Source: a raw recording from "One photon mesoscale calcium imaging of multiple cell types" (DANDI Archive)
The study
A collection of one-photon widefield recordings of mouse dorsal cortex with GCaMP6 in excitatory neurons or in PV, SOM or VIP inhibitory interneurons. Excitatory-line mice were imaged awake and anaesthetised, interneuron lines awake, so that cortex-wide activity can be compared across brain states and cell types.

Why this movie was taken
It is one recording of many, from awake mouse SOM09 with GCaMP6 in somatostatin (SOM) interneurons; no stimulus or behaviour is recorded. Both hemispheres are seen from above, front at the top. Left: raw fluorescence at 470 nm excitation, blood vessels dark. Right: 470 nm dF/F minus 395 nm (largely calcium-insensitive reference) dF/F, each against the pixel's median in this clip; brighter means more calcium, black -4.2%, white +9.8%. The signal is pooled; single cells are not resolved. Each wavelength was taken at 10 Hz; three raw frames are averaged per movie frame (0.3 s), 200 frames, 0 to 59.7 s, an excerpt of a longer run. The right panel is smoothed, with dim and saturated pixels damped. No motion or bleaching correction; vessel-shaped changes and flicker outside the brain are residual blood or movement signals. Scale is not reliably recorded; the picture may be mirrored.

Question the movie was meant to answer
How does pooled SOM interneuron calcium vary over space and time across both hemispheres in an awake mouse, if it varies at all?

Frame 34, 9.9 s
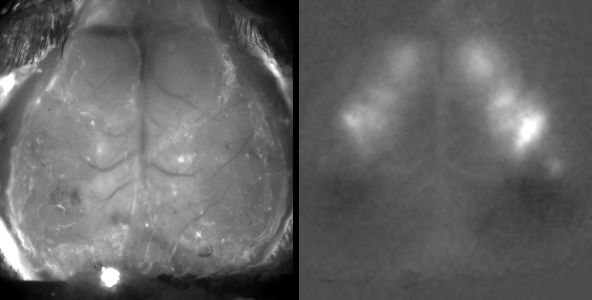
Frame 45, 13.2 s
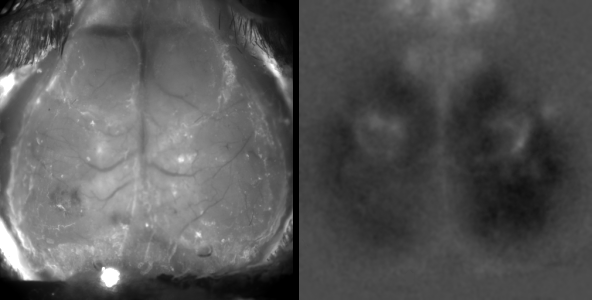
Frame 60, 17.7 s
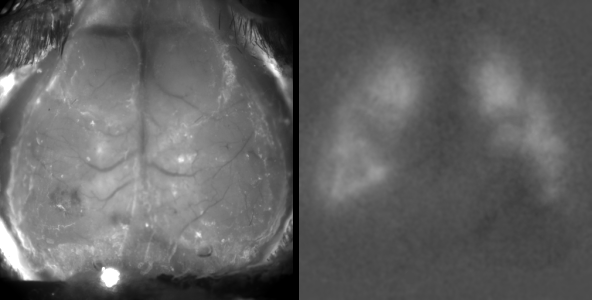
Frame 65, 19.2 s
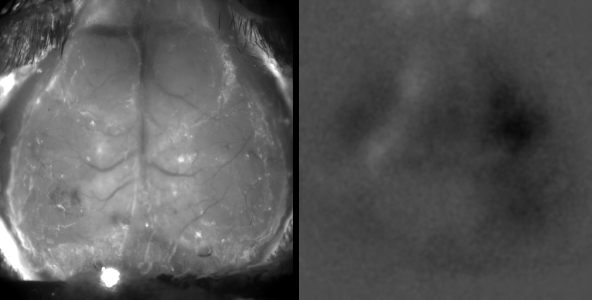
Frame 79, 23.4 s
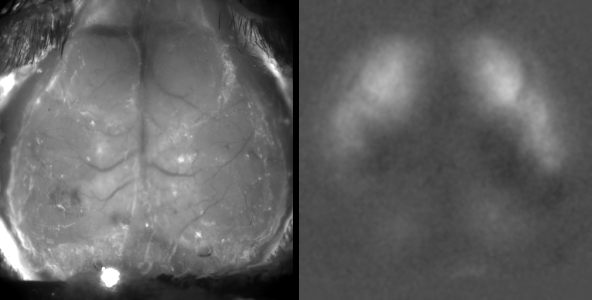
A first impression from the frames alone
A narrow SOM streak is active at the same place and angle in several separate events, including alone inside a broad low. SOM interneurons in one slender, obliquely oriented territory are the most active spot at 9.9-11.7 s. They remain as a thin remnant while the surround drops below median at 13.2-13.5 s. They are active again almost alone at 33.9 s, inside a deep bilateral low. The conserved place and orientation suggest a fixed microterritory with its own drive, such as one body-part representation, rather than a chance wave crest. Other possibilities are a patch of high GCaMP6 expression, a gap between vessels, or a hyperexcitable spot; focal hyperexcitability is known from some excitatory GCaMP6 lines but not established here. The notes say the 33.9 s streak is absent from the reference. Activity of an inhibitory class while its neighbours are quiet is unexpected if SOM cells only follow a shared cortical drive.

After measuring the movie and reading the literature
A thin strip of cortex lights up twice
In one awake mouse, a slender oblique strip of cortex in which inhibitory (somatostatin) neurons are imaged lit up in the same place in two of two clear episodes, in one of them while the cortex around it was dimmer than usual; what drives it was not tested.

What drives the strip is untested: there is no touch map, behaviour video, excitatory signal in the same mouse, or raw reference movie. What follows is what can be seen.

The streak is real. It is an oblique strip about 31 by 9 pixels in the lateral part of the right-hand hemisphere, centred near (225,135). It appears in two of two clear events in this mouse, 9.6-13.8 s and 32.4-35 s, with pattern correlations of 0.64-0.87 between them; three other active epochs give -0.17 to 0.21, and two earlier ones are intermediate. In event 2 it reaches +1.8% at 33.9 s with its flank at -1.2% and posterior cortex at -2 to -3%. 'Below median' means lower than usual in this 60 s excerpt, not silent. In event 1 it is the core of a broad event, and by 13.5 s it is itself below median.

Technical explanations are unlikely. The strip is equally clear in raw 470 nm fluorescence, the implied reference has 0.02% or less against 0.9-1.8%, baseline and variability maps do not mark it, and rigid shift is at most 0.06 pixel. Smoothing and averaging could not create it, but pooling over depth means axons and dendrites may contribute.

Several results limit the meaning. The strip shares 89% of its variance with its flank, so local drive is added to a common fluctuation rather than independent. Elongated bright spots are common in the SOM and VIP movies. A mirror spot appears in event 2, though the clip-wide mirror correlation is not specific. One of two other SOM mice, SOM11, has a strip of like size, angle and place that outlasts its surround; but the strict search missed it, it was found after looking, and mice are not registered. VIP09 has a similar streak in a bright surround.

A movement link is weak. Both onsets fall near nose-edge brightness bursts and smoothed nose change follows the strip (r 0.56), but the unsmoothed rank correlation is 0.08 and the largest burst, at 42 s, gave almost no streak.

I commit, at about 60%, to a fixed small territory, probably somatosensory, with local drive added to shared activity. A broad event's slow part (15%) and focal hyperexcitability (10%) remain. Compartment-specific SOM recruitment in S1 is known (PMC13485306), so this is a new case of a known kind. Two events in one mouse cannot show that SOM cells differ here from nearby excitatory cells. The decisive test is touch mapping with video, in SOM and excitatory lines, over full runs.

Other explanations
1. Wave crest or slow-decaying part of a broad event, about 15%. For: 89% shared variance, and the peak slides along the strip in event 1. Against: event 2 rises inside a low and matches event 1 at r 0.64-0.87.
2. Focal hyperexcitability, about 10%. For: anterolateral place and a mirror spot fit the events in PMC5604087. Against: those are brief, stereotyped, 0.1-0.5 Hz; here two events of 2-4 s with changing internal shape. No LFP, so not excluded.
3. Vessel gap, expression hotspot or gain, about 4%. Against: a check. Small branches cross the strip and may cause the dip along it.
4. Blood or movement artefact, under 4%. Against: checks. The 395 signal was inferred, not seen.
5. Pooling and processing. The image pools depth and neuropil, so the strip may be SOM axons or dendrites rather than cell bodies. 'Low' is relative to the median of a 60 s excerpt. Smoothing (1.5 px) would widen, not create, a strip; three-frame averaging (0.3 s) cannot create 2-4 s events; the strip is visible without my high-pass filter and in raw 470.
6. Local excitation common to all cell types: compatible with the explanation, untestable here.
The rest is unassigned.

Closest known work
Nearest, PMC13485306 (opened, passages): SST and VIP cells are denser in layer 4 septa than barrels, and SST cells are recruited by repeated multi-whisker stimuli. Same: SOM activity tied to fine S1 compartments. Differs: evoked, cellular. Left as new: a spontaneous 30 px strip, twice in one mouse, once in a low.
PMC10097678 (opened, passages): wide-field forelimb touch and proprioception maps, mentioning the dysgranular zone between forelimb and orofacial S1. Differs: excitatory layer 2/3 cells, evoked, no isolated strip.
PMC5604087 (opened, passages): aberrant epileptiform events in GCaMP6 lines, anterolateral, nearly always bilateral. Differs: brief, periodic, mainly excitatory-line mice.
PMC10120783 (abstract only): wide-field locomotion maps, different question.

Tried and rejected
Clipping: right panel saturates in frames 35-40, so event 1 was re-measured in 470-only dF/F. Apparent 395 contrast there: rejected as clipping. Rigid motion: rejected. Expression, saturation and gain: rejected. Strict one-sidedness: doubtful, a weak mirror spot exists in event 2. Fur motion: no relation. SOM11 frames 164-172: partly match the SOM11 template (r 0.5-0.7) but look like a broad bright band, not counted. SOM11 vertical line at the lateral edge: window-edge artefact by shape and place. Rotation-template scan: too unspecific. Search allowance ran out before a search on SOM subtypes and whisking. My first draft said SOM11 had no nose burst; its own numbers (frame 5 among the top 12) make that uninformative instead.

